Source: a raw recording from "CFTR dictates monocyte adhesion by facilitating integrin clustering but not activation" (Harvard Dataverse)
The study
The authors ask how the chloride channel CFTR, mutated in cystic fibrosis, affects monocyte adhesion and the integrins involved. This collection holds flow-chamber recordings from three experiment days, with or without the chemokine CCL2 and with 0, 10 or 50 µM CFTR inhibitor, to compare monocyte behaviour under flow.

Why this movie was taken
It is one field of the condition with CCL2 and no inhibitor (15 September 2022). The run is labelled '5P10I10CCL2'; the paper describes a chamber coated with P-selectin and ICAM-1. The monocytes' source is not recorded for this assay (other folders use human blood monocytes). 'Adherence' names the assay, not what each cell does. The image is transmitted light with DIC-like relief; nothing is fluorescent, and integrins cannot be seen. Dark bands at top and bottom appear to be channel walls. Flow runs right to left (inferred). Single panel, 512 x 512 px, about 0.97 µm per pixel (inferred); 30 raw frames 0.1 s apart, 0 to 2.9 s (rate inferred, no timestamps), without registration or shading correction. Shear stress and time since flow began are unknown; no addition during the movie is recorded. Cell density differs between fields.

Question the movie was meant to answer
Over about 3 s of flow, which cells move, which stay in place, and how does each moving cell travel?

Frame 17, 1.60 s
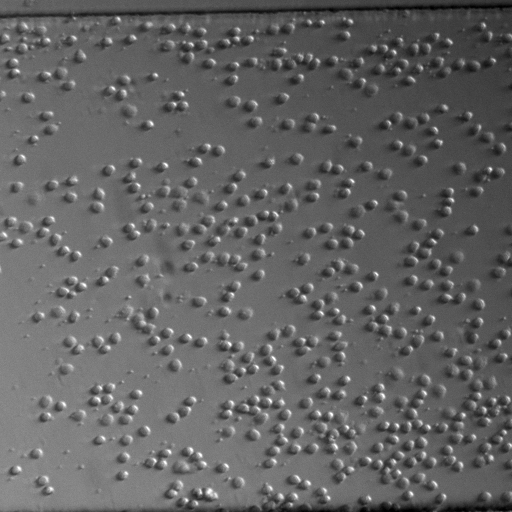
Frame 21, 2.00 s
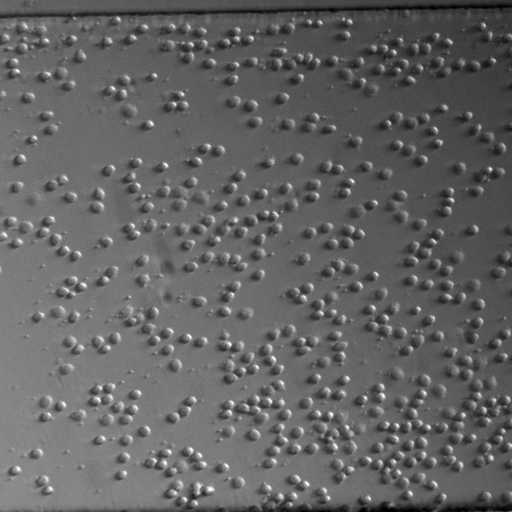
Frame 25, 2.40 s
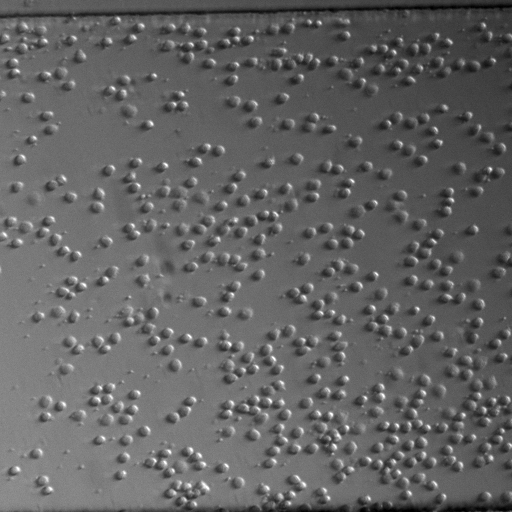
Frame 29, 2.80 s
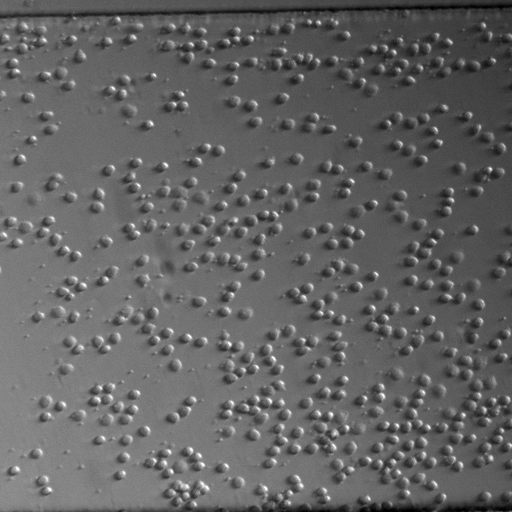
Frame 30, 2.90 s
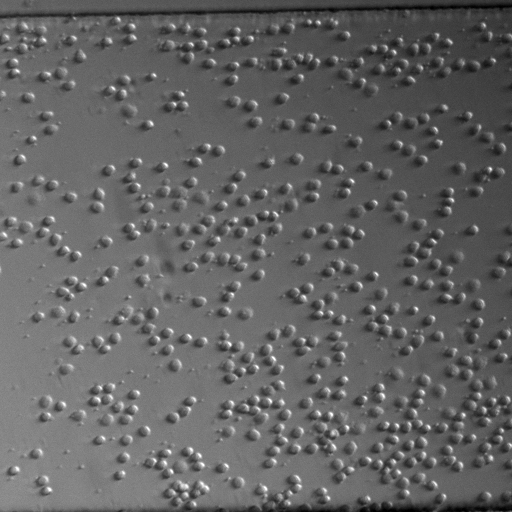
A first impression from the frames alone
A cell holds, steps against a neighbour, shows a trailing strand, then jumps about 18 µm past it and leaves a fragment. Frames: the cell barely moves until about 1.7 s, closes on its neighbour by 2.0 s and works round it by 2.8 s, when a thin strand is visible on its upstream side. One frame later it lies about 18 µm farther downstream, the strand is gone and a small body remains on the floor. Established: tether rupture makes neutrophils jump forward on P-selectin (PMC4928115). Inference: one long membrane tether may have carried most of the load in an otherwise weakly bonded monocyte, and may have broken or been shed. Release from the neighbour is the main alternative.

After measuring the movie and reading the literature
Monocyte slips past neighbour; its "fragment" predates the jump
One slowly rolling monocyte was held against a fixed neighbour for about 0.8 s and then moved about 17 µm in a tenth of a second, but the speck it seemed to leave behind was already there before the jump and was probably fixed to the chamber floor before the cell rolled over it.

What cannot be tested comes first. These unlabelled frames, 0.1 s apart, cannot show tethers, bonds or forces. There is one cell, one jump and one frame after it, and nothing from before the cell arrived. The source paper could not be opened.

The motion is real. A monocyte creeps less than 2 µm in 1.7 s, moves about 8 µm in two frames and comes to rest against a neighbour that never moves. It stays in contact from about 2.0 s, works across its flank by 2.8 s, and one frame later lies about 17.5 µm downstream. A small body is then visible where its upstream edge had been.

The cell did not make that body by jumping. The body is the same in the frame before and the frame after (correlation 0.89) and is partly resolved from about 2.2 s. Whether it was there before the cell stepped over the spot is less certain, because the cell's shadow covers it. A feature fixed to the floor should not shift as the cell creeps. A fixed body at the final spot explains the early changes at 0.55-0.69 of its final amplitude, also in two comparisons that share no frames. Only 1 of 83 other slow movers in six movies fits as well, and 4 of 4 synthetic bodies were recovered. Against this, direct template matching found nothing, a simpler edge test was inconsistent and a crowded control matched at another offset. I put an earlier fixed feature at about 80%. It could still be the cell's own foot.

Release from the neighbour is inferred. Of five jumps inspected elsewhere, four began in contact with other cells and none left a visible body; one began without clear contact. My detector missed the focal jump, so these are examples, not rates. A short dark tail does point at the body in the last frames before release, so a trailing bond may have helped.

The data themselves help make the illusion. The cell's relief shadow hides the body, averaging was used for early frames, and the recording stops one frame after it is uncovered. Contrast is fixed; there is no drift or repeated frame.

Tether rupture with forward jumps (PMC4928115) and pieces left by broken tethers (PMC8230032) are described for neutrophils. Nothing established here goes beyond them. A membrane dye and faster imaging, started before the cell arrives, would settle what remains.

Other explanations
1. A short trailing bond to the body or nearby floor also held the cell and let go between f29 and f30. For: tail-like edge in f28-29, gone in f30; 1 of 5 jumps elsewhere lacks clear contact. Against: only a few pixels, may be the deformed cell's own shadow or motion within the exposure. ~25-30% as a real contribution.
2. The body is the cell's own foot, planted before 1.7 s and torn off later. For: in f1-10 the dark feature is continuous with the cell's downstream shadow; the fixed-body test cannot tell debris from a foot. Against: similar bodies are scattered over the floor. ~12%.
3. The body was deposited or exposed by the cell between 1.8 and 2.2 s, so the early fit is chance or cell rotation. For: NCC 0.14 and inconsistent 1-D test; 1 of 83 null cells fits as well. Against: two frame pairings sharing no frames agree. ~12%.
4. A long tether carried most of the load, broke at the jump and left a new fragment (first reader). Against: body unchanged across the jump; no long strand resolved. <5%.
5. The cell in f30 is a different one. Against: the waiting cell is gone and one similar cell appears just downstream. ~3%.
6. Drift, splice or repeated frame: excluded.

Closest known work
Nearest: PMC4928115 (opened, passages): neutrophils on P-selectin at 10 dyn/cm² jump forward when a labelled tether breaks (step 1.7x the next; several breaks together give a very large jump). Same: trailing extension, then a jump. Differs: membrane label, resolved tethers, no neighbour in the way. 
PMC8230032 (opened, passages): review; jumps of about 2 µm, and tethers broken along their length leave pieces (ENDS). Differs: the jump here is ~17.5 µm and the body predates it. 
PMC3656870 (opened, passages): AFM, THP-1 monocytes on VCAM-1 with MCP-1 (CCL2), tethers as units of arrest; no rolling. 
PMC3281875 (not opened, abstract): flow around adherent cells and cell-cell interaction at the wall, tumour cells and leukocytes.
Left as new: nothing established; at most one unlabelled monocyte example of release from a neighbour.

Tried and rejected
Template match of the f30 body in f1-18: NCC 0.14; the cell's shadow overlies it, so neither supports nor excludes. 1-D tip test: fixed in one row band, inconsistent in others; counts against, not relied on. DIC integration: too streaky. Template tracker lost the cell after f23; crescent centroids used instead. Jump detector: 6 hits in 5 movies but missed the focal jump, so it fails its own positive control and gives no rates; 5 of 6 hits were inspected. Automatic 'new body' hits in CCL2 f1 (296,345), NA f5 and NA 50 µM f4 look like surface texture or no clear body. The one null cell fitting as well as the focal one (CCL2 f2 at 113,453) never moves off the spot, so whether a body lies there is unknown. Not possible here: membrane label, faster frames, frames before the cell arrived or after 2.9 s.

